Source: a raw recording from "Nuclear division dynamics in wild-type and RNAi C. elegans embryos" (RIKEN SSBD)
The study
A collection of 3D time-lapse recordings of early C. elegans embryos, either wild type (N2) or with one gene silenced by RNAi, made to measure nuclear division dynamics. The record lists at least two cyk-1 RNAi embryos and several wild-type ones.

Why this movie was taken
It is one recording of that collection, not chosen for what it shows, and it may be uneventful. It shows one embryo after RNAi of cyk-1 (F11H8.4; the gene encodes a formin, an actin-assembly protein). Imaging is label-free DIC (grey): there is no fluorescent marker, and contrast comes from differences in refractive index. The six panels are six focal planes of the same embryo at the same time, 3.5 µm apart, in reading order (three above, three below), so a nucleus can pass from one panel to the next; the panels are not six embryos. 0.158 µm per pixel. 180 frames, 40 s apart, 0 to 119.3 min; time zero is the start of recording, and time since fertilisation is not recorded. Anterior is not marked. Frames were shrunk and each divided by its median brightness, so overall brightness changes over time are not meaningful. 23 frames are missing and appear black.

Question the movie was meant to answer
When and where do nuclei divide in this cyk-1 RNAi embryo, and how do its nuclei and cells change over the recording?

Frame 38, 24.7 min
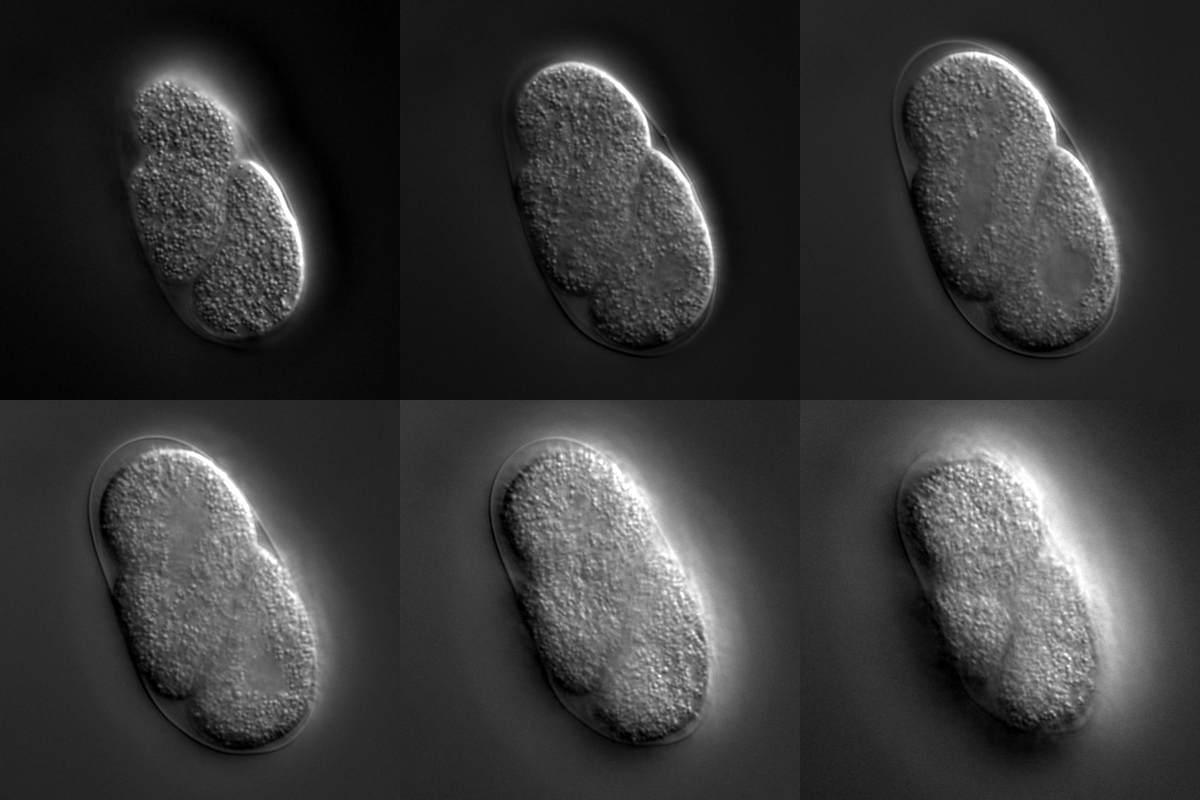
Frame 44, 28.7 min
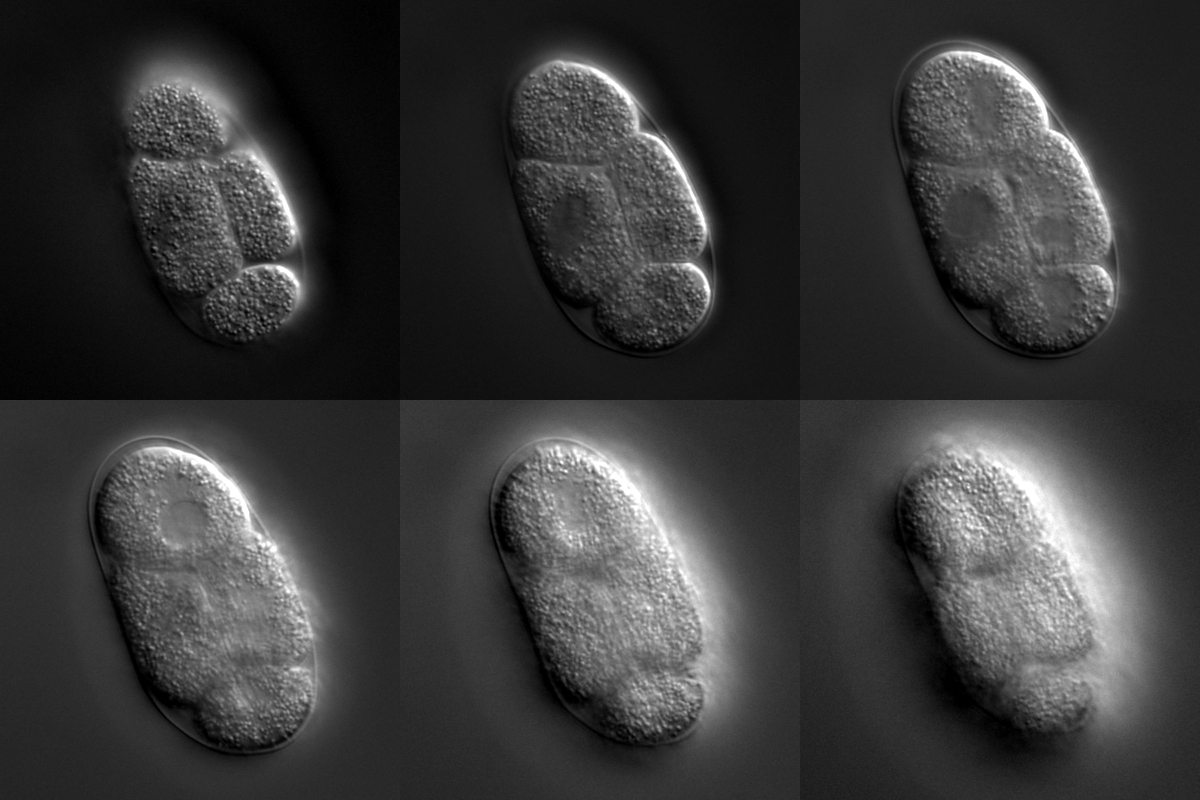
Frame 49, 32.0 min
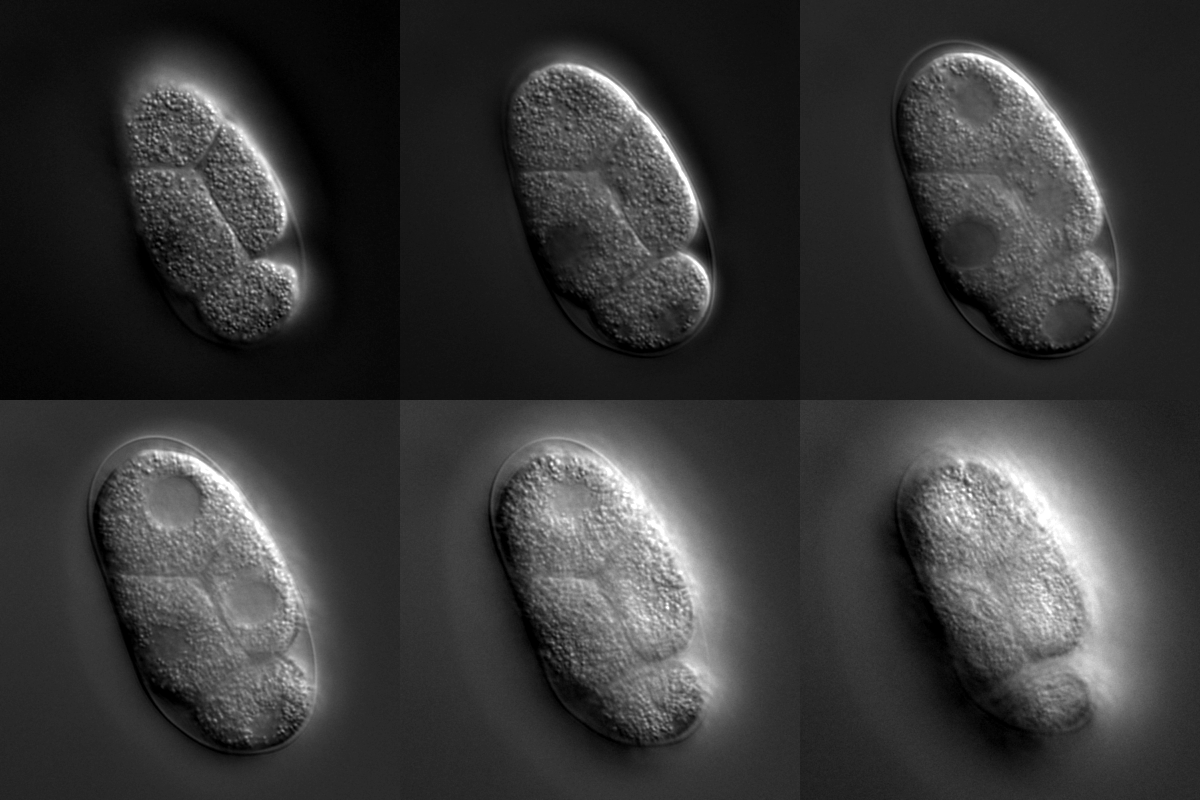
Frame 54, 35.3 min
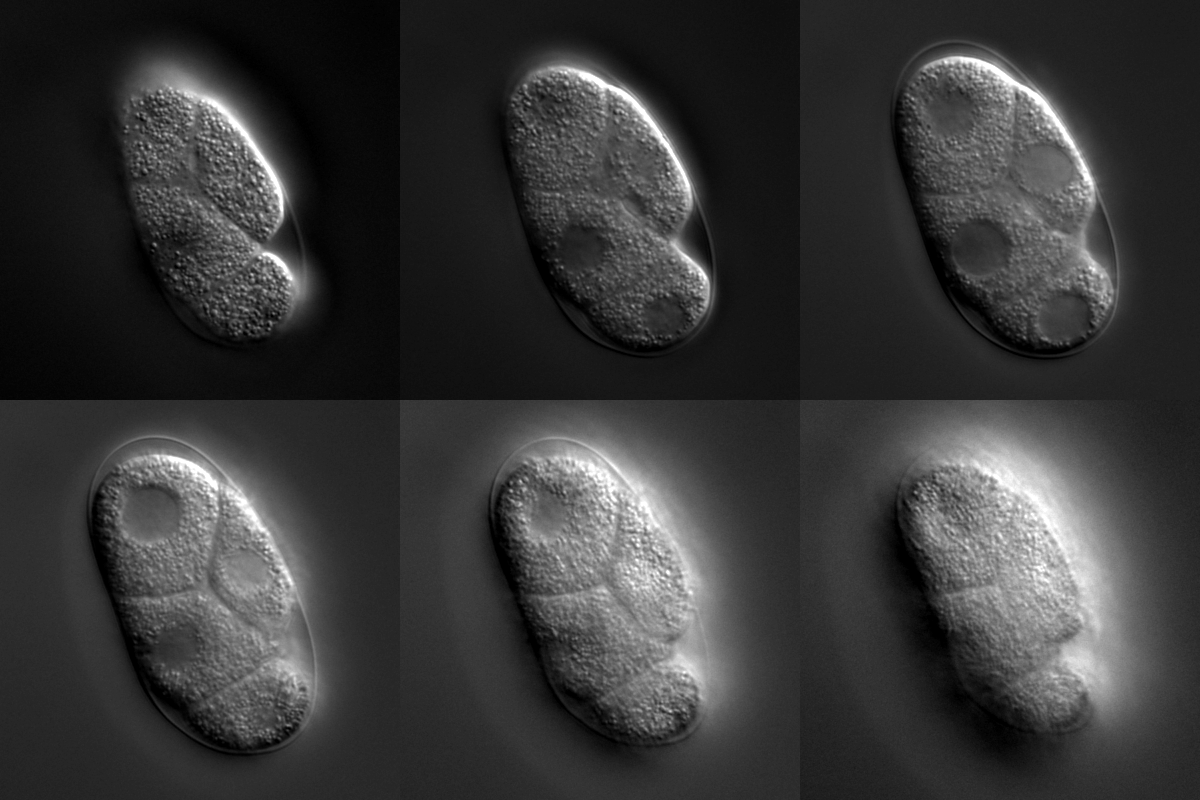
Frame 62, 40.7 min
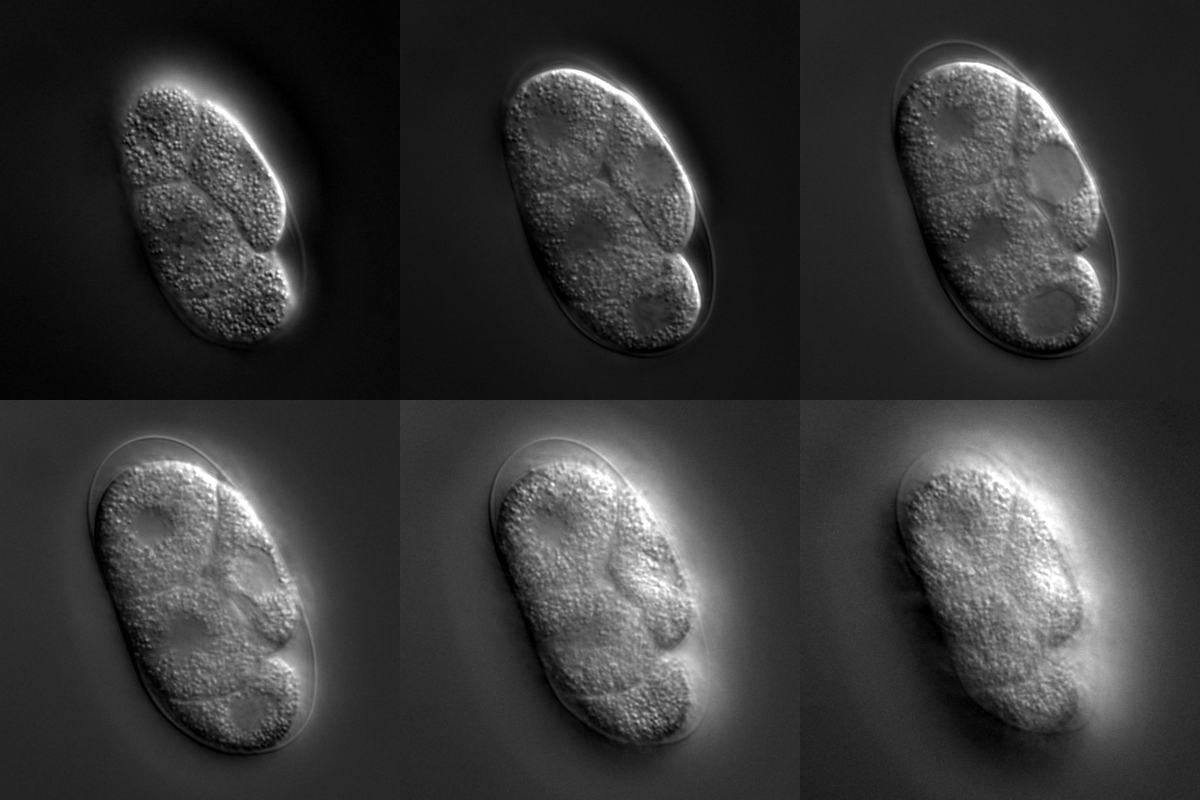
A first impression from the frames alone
AB cycles lengthen more with each round and stall before the next expected division. From the zygote onward, AB-line divisions come about 16, 20, 18 and 29 min apart, against roughly 13, 14, 13 and 17 to 18 min in wild-type recordings noted earlier. Most AB nuclei are still round at 119.3 min. Inference: extra DNA in a fixed cytoplasmic volume could exhaust replication or cell-cycle factors earlier and slow later cycles most. Temperature, imaging stress and the RNAi itself remain alternatives.

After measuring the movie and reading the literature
One small RNAi embryo's cell cycles lengthen prematurely
In one cyk-1-depleted worm embryo, the front-lineage cells divided nearly on time at first, then about 1.4 times and finally about 1.8 times slower than in four normal embryos, while the claimed final stall cannot be judged because the recording ends too soon.

What could not be tested comes first: ploidy, DNA replication, temperature and the next AB division. The cause of the slowing is therefore open.

What is seen concerns one embryo against four wild types. AB-lineage cells divide nearly together, so each round gives a burst of movement. I timed these bursts by eye and with a motion signal; two wild types rest on the signal alone. Wild-type intervals agree closely: 13.3, 14.8, 16.2, 25.0 and 27.3 min from AB onward. The cyk-1 embryo takes 18.0, 20.7 and 28.7 min, longer than 4 of 4 wild types each time. Its first cycle is nearly normal.

The rise is real but coarser than claimed. The AB2 division is uncertain (f62-68), and moving it changes which of the first two AB intervals is more delayed. Leaving it out, AB to AB4 is 1.38 times wild type and AB4 to AB8 is 1.77 times. The reader's division near 44-46 min is EMS rather than AB.

The stall is not supported. Only 27.3 min remain after AB8, while wild type needs 25 min and this embryo, at its own pace, about 44. Small unassigned movements at f149 and f176 also prevent calling the embryo silent.

Wild type slows in the same way one round later. A one-round shift leaves ratios of 1.15-1.28, but I chose that shift after seeing the data, and it does not remove the delay. The embryo has about 0.71 of the mean wild-type volume and three nucleus-like areas in frame 1. Extra DNA in a small cytoplasm is a possible cause, and triploidy is inferred.

Evidence against it: the second cyk-1 embryo, equally small, has irregular waves of 16.7, 20.7, 14.0 and 23.3 min after a failed first cleavage. It does not repeat the progression, and its slow rounds suggest that RNAi or size may slow cycles without extra DNA. No control is matched by year, and temperature is not recorded. Mitotic peak width, which might have excluded cooling, is inconsistent between rounds. Published size scaling (PMC4309120) predicts only about 1.1 times.

Projection or averaging cannot explain it: the planes are raw optical sections, and timing errors are 1-2 min against a 12.5 min excess.

Size-dependent AB lengthening in C. elegans (PMC4309120) and DNA-dependent lengthening in Xenopus (PMC5554259, abstract) are known. What is left is a single suggestive case.

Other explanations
1. General RNAi or ill-health slowing unrelated to ploidy, about 30%. For: some slow rounds in the second cyk-1 embryo; EMS also late (P1->EMS about 20 vs about 17 min, one wild type). Against: near-normal first cycle.
2. Temperature or accumulating light damage, about 20%. For: temperature unrecorded; file names date wild types to 2003, main to 2004, second cyk-1 to 2007, so no control is matched. A constant offset would give a constant ratio, but drift or accumulating damage could give a growing one. Mitotic peak width at AB8 is 4 frames in main vs 4, 4, 3, 3, which weakly argues against slowed mitosis; but at AB2 main is broader (12 vs 3-8), and at AB narrower (3 vs 6-7), so width is a poor test.
3. Small size alone, about 10%. The published AB exponent (0.81 in radius) predicts about 1.1x at every round (inference), fitting the first cycle but not 1.77. 
4. Artefact, under 5%. Projection and averaging: none; six optical planes 3.5 um apart were used, so nuclei between planes can be missed. Frame shrinking and brightness division do not alter timing. Missing frames and 40 s sampling give 1-2 min error, less than the 12.5 min excess at AB4->AB8. Whole-embryo peaks can blend lineages; this does affect AB2.
5. True arrest at the end: untestable (censored).

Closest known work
Nearest opened: PMC4309120 (passages). Same: in wild-type C. elegans, cycle duration rises as cells get smaller, AB moderately size-correlated, with nucleus/cell volume ratio proposed as control. Different: passages read deal with size and ima-3, not extra DNA or cyk-1. Left as new: only that one small cyk-1 embryo shows excess lengthening beyond what that exponent predicts.
PMC5554259 (abstract only): in Xenopus, DNA amount and nuclear size both shift the timing of cycle lengthening. Same principle, other animal.
PMC2323969 (opened, passages): severe actin depletion causes polar-body and chromosome-segregation defects in C. elegans; passages read report no later AB lengthening.
PMC10593782 (opened, passages): tetraploid C. elegans are viable with larger embryos; no early cleavage timing in passages read.
PMC5058509 (opened, passages): replication stress delays early C. elegans cycles via ATR/CHK1; drugs and UV, not ploidy.
PMC6054530, PMC11536048 (not opened): CYK-1 and cytokinesis.

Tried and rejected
Smooth-area signal for nuclear envelope breakdown: too gradual. Parallel run: no output. Close-ups: picture limit reached. First size segmentation failed for three movies, redone with Otsu. Wild-type P0 motion peaks are broad, so P0 was read by eye where possible. Mitotic peak width: rejected as a strong test because it disagrees between rounds. Claim of a steady rise at every round: withdrawn, since it depends on the AB2 time. My earlier 50% for the ratio explanation: lowered.

